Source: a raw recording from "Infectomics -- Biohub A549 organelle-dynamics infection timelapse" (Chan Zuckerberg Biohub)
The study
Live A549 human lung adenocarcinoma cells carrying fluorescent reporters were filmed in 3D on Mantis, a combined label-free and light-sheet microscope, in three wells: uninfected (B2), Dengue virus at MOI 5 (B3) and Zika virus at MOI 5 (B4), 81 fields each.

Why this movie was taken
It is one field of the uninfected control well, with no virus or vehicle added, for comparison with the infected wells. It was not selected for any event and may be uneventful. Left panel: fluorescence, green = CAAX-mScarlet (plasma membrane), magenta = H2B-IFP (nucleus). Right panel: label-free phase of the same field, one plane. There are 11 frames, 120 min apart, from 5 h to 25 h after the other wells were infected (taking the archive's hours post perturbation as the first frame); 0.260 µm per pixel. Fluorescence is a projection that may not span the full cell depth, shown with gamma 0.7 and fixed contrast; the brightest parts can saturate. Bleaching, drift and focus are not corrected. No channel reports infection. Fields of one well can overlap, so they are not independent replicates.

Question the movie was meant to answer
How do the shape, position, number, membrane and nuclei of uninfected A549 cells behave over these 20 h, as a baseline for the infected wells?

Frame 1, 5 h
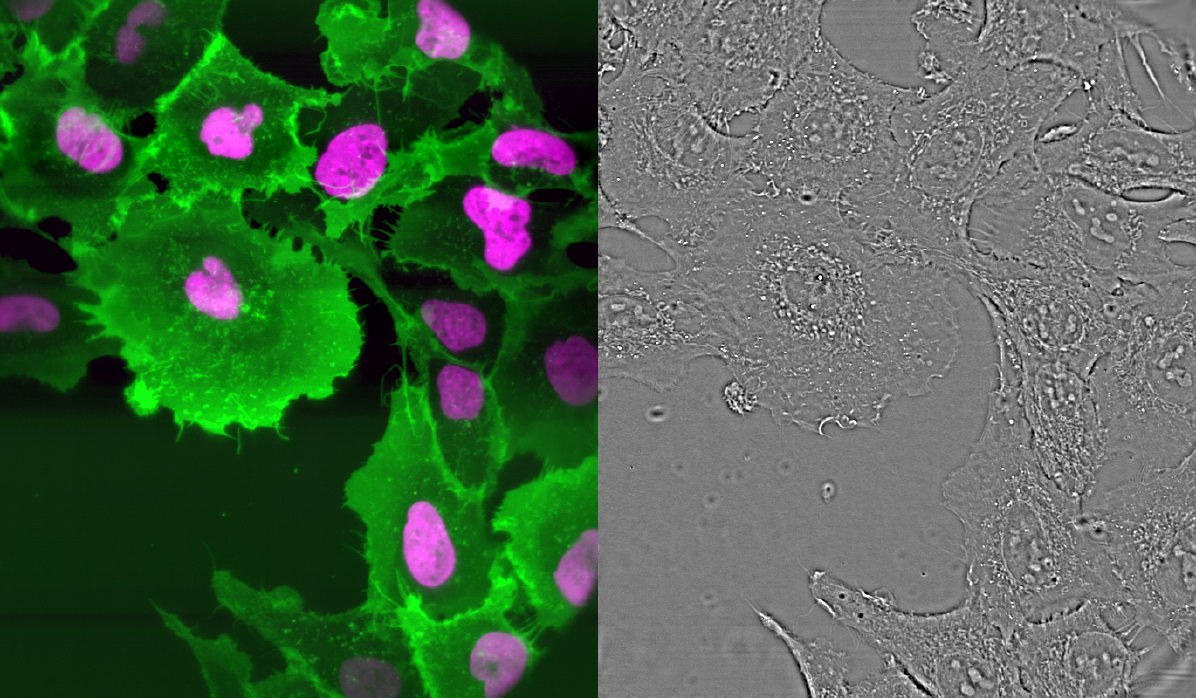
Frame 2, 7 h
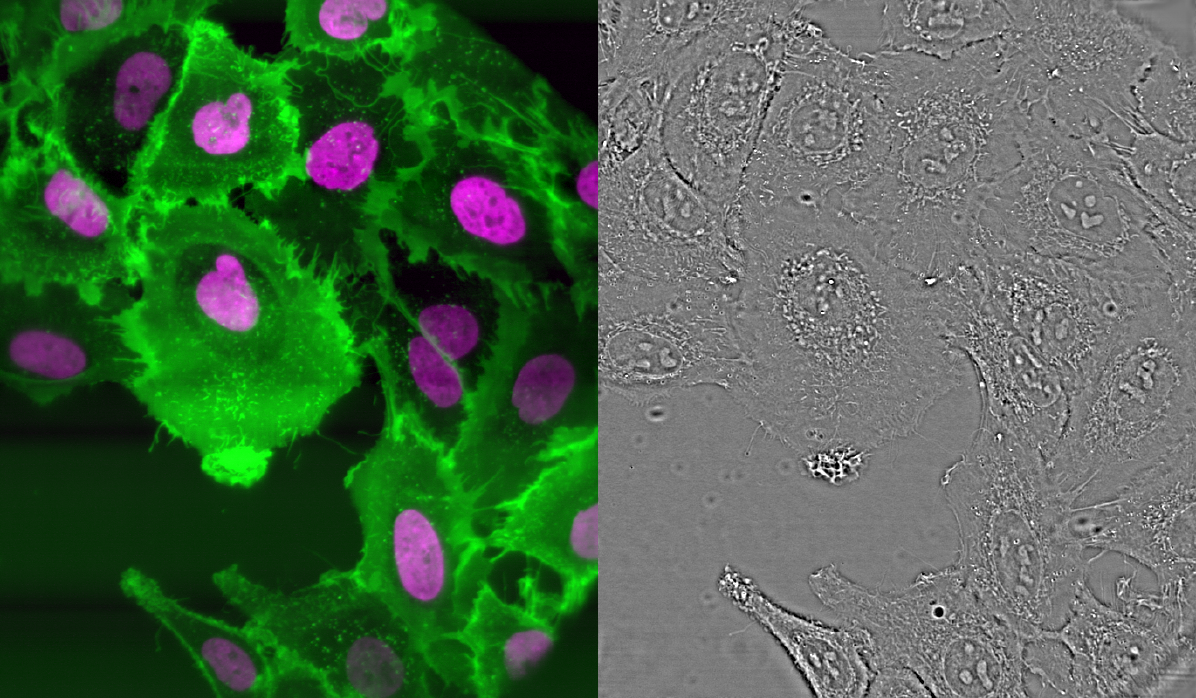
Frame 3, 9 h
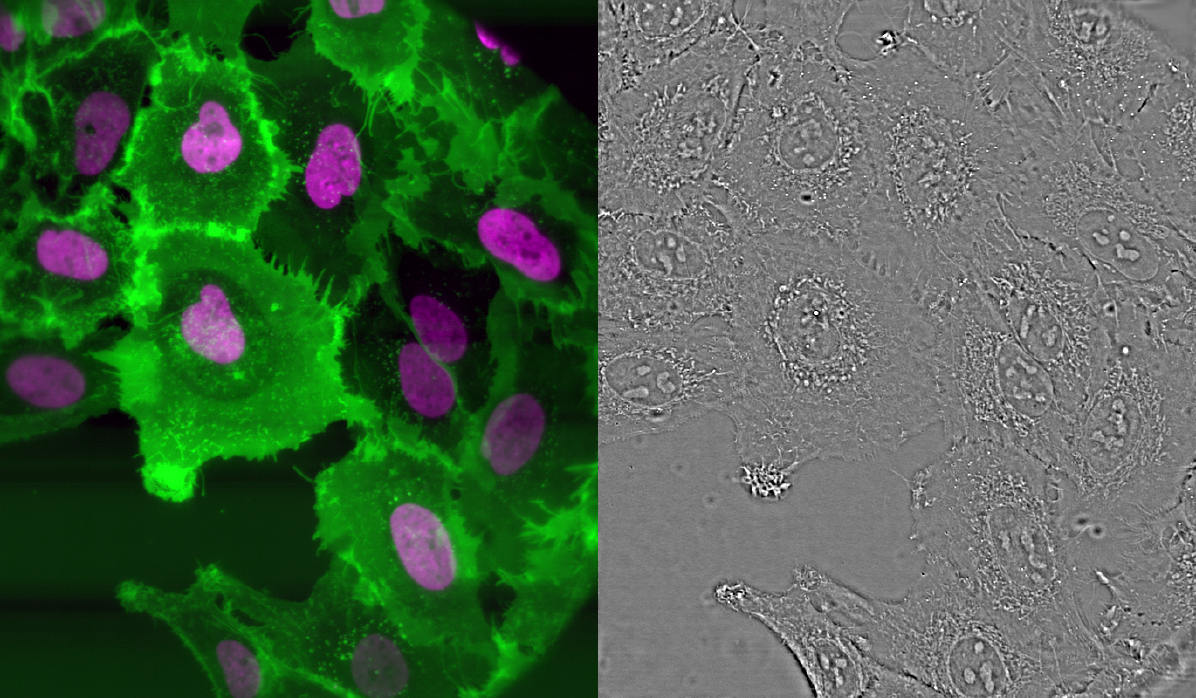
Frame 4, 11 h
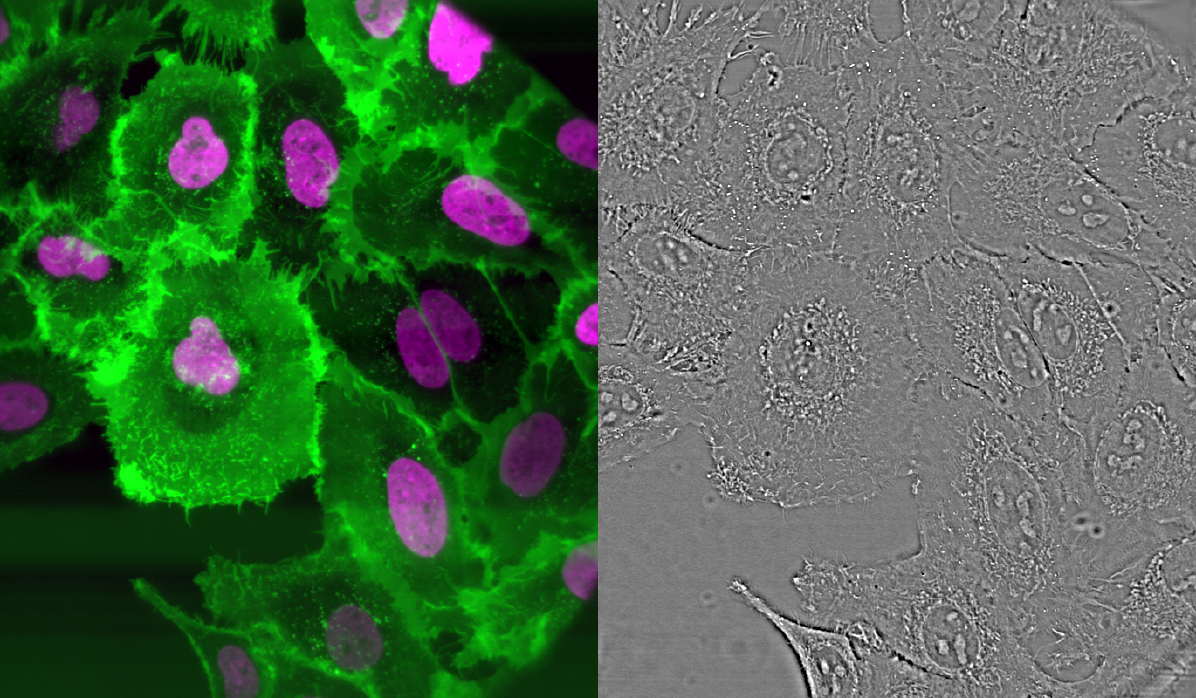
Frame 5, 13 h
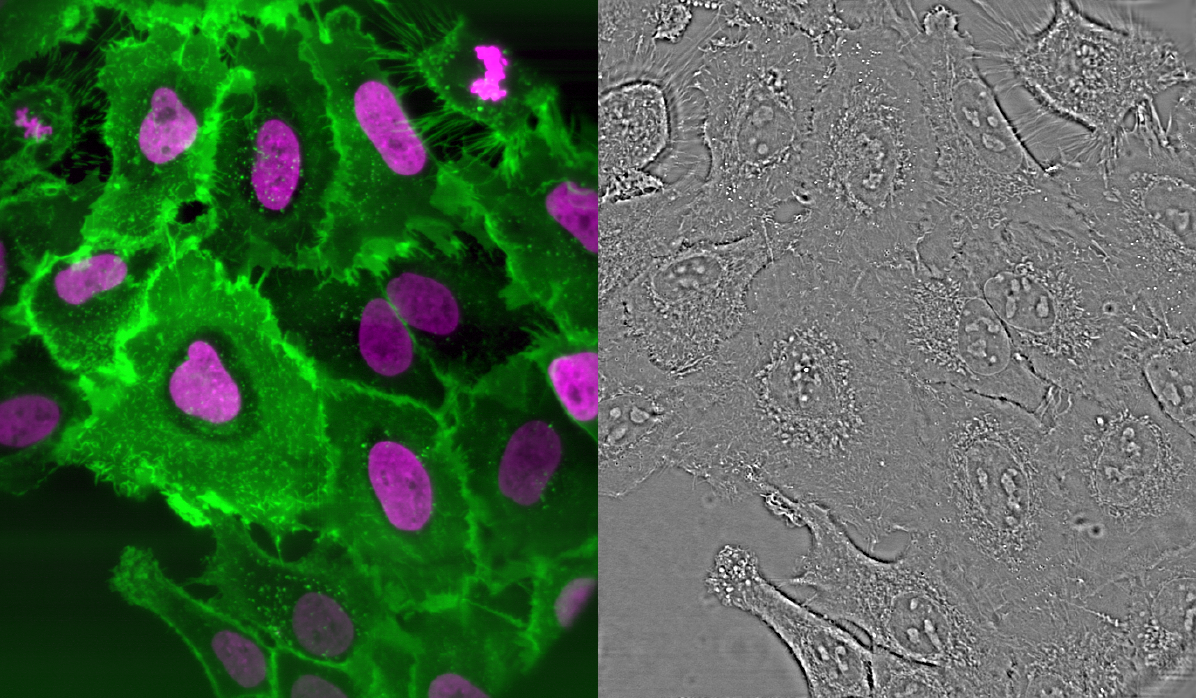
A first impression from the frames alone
Membrane sheets with ragged edges cross neighbouring nuclei, suggesting extensive cell overlap. Seen: pale sectors with fan-like or spiky edges lie across nuclei where CAAX-mScarlet coincides with H2B-IFP, and they continue into membrane outside the nucleus. The H2B-IFP outline is largely unchanged. Inference: neighbours extend lamellae over or under the nuclear region, so contact inhibition is incomplete in this sheet. Nuclear-envelope folds carrying prenylated reporter are a weaker alternative for the broad sectors, but could explain thin lines across some nuclei.

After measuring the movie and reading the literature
Membrane sheets cross nuclei in crowded lung cells
In one field of crowded lung cancer cells, about a third of the nuclei checked by eye (14 of 44) had a thin sheet of cell membrane lying across them in projection, most probably the edge of a neighbouring cell, although the images cannot prove whose membrane it is.

Whose membrane lies across these nuclei cannot be proved here. Sections through the stack or two membrane colours would show it, and neither is available. The substitute test failed its control: sheet brightness follows the membrane just outside on the same side, but so do random halves of nuclei without sheets (0.33-0.56). Adjacency alone can give that result, so I have withdrawn it as evidence.

The sheets themselves are real. By eye, 14 of 44 nuclei in frames 8 and 10 carry a clear broad sheet and 8 more a probable one (one reader, not blind, some cells counted in both frames). Each clear sheet is a green plateau that crosses part of the nucleus; the best examples end in a serrated or comb-like edge and continue outside the nuclear outline. The nuclear label under the sheets is unchanged, 1.02 against 1.01 in nuclei without them. The edge is about a micrometre wide. Bleed-through and blur do not explain the clear examples. An automatic detector flagged 98 of 185 nuclei over the movie, but 5 of 25 checked were plainly wrong and 6 only probable.

A neighbour's lamella remains the best reading, at about 0.77. The free edges look like lamellar edges at gaps, and in places a dim cell has a sheet beside a brighter cell. Against this, a solitary two-nucleus cell shows a similar pale patch, so the cell's own surface can imitate a sheet. Brightness also leans outward in nuclei without sheets (38 against 16 of 85), though less than in flagged ones (68 against 12 of 95). Crowding did not predict sheets in five of six movies. Because the picture is a projection, it shows two structures at one position, not contact or order in depth. Fine lines are a mixed class that may include envelope folds.

Sheets were seen in all five other movies opened, including one Dengue-well and one Zika-well field, so they are not special to this field; no comparison between wells is made.

The step to failed contact inhibition is not supported. Two-hour frames do not resolve collisions, and MDCK and endothelial sheets with junctions also overlap.

The record reports no results, and a search found no paper. The nearest paper opened, PMC8784505, measured overlap in two-colour MDCK sheets. What is left is a further example in A549 cells, useful as a warning that flat outlines drawn on these projections may misassign membrane.

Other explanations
Own-cell membrane (ruffle, fold, or own surface entering the projected slab): about 0.17 for broad sheets. For: the solitary pair's patch; the brightness match does not exclude it. Against: serrated free edges continuous with membrane outside the nucleus.
Nuclear-envelope folds carrying the reporter: about 0.03 for broad sheets, perhaps 0.2 for thin lines. Against: sheets extend past the H2B outline. Lines on lobed nuclei remain possible folds.
Imaging artefact (bleed-through, stripes, blur, saturation): about 0.03 for the clear examples. Against: H2B ratio 1.02 and sharp green-only edges. For some cases: the striped nucleus in other7 frame 6.
Projection: overlap in the picture is itself a product of projecting the stack, so it shows two structures at one x,y position, not contact or layering. The projection can place an own-cell dorsal fold and a neighbour's ventral lamella in the same way. It cannot by itself create the serrated edge.
Crowding as driver: rho with nuclear count -0.13 (p 0.70) in main; only other3 rises (0.74, p 0.009, uncorrected for six movies).

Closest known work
PMC8784505 (opened): nearest. Two-colour MDCKII sheets filmed for 10 h; area and change of overlap between a cell and its neighbours measured as cryptic lamellipodia, described as protrusions beneath the cell in front. Same: dynamic overlap in an epithelial sheet. Differs: MDCKII, actin label, and two colours that do identify the owner. What is left as new is only the A549 setting and the overlap reaching nuclei, and here ownership is inferred.
PMC4320108 (opened at passages): endothelial local lamellipodia pass the junction belt and transiently overlap adjacent cells; passages read do not concern nuclei.
PMC10173786 (opened at passages): lamellipodia-like protrusions at MDCK junctions; passages read do not treat sheets across nuclei.
PMC2927909 (opened at one passage; abstract): contact-inhibition review; malignant cells have diminished contact inhibition.
PMC5001623 (abstract only): cells that lose contact inhibition pile up, with overlapping nuclei, as a segmentation problem.
No A549 membrane-overlap paper appeared in the searches made.

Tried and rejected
Brightness matching as proof of ownership: withdrawn, since unflagged nuclei with random halves gave 0.33-0.56.
Continuity as proof: weakened; unflagged nuclei also lean the same way, 38 against 16 of 85 in main.
Persistence over 2 h: uninformative, median green correlation 0.34 in main while the H2B control was only 0.22 (0.34-0.54 elsewhere).
Crowding: no relation in main; nearest nucleus 23.6 µm (strict) against 28.2 µm in main, but reversed in three of the five other movies.
Detector prevalence 98/185: rejected after the contact sheets.
Solitary cells: none plainly solitary was flagged, but one pair has a pale patch by eye, and the puncta-rich bright cell was flagged in main frames 1-3.
Infection comparison: one field per virus, not attempted.

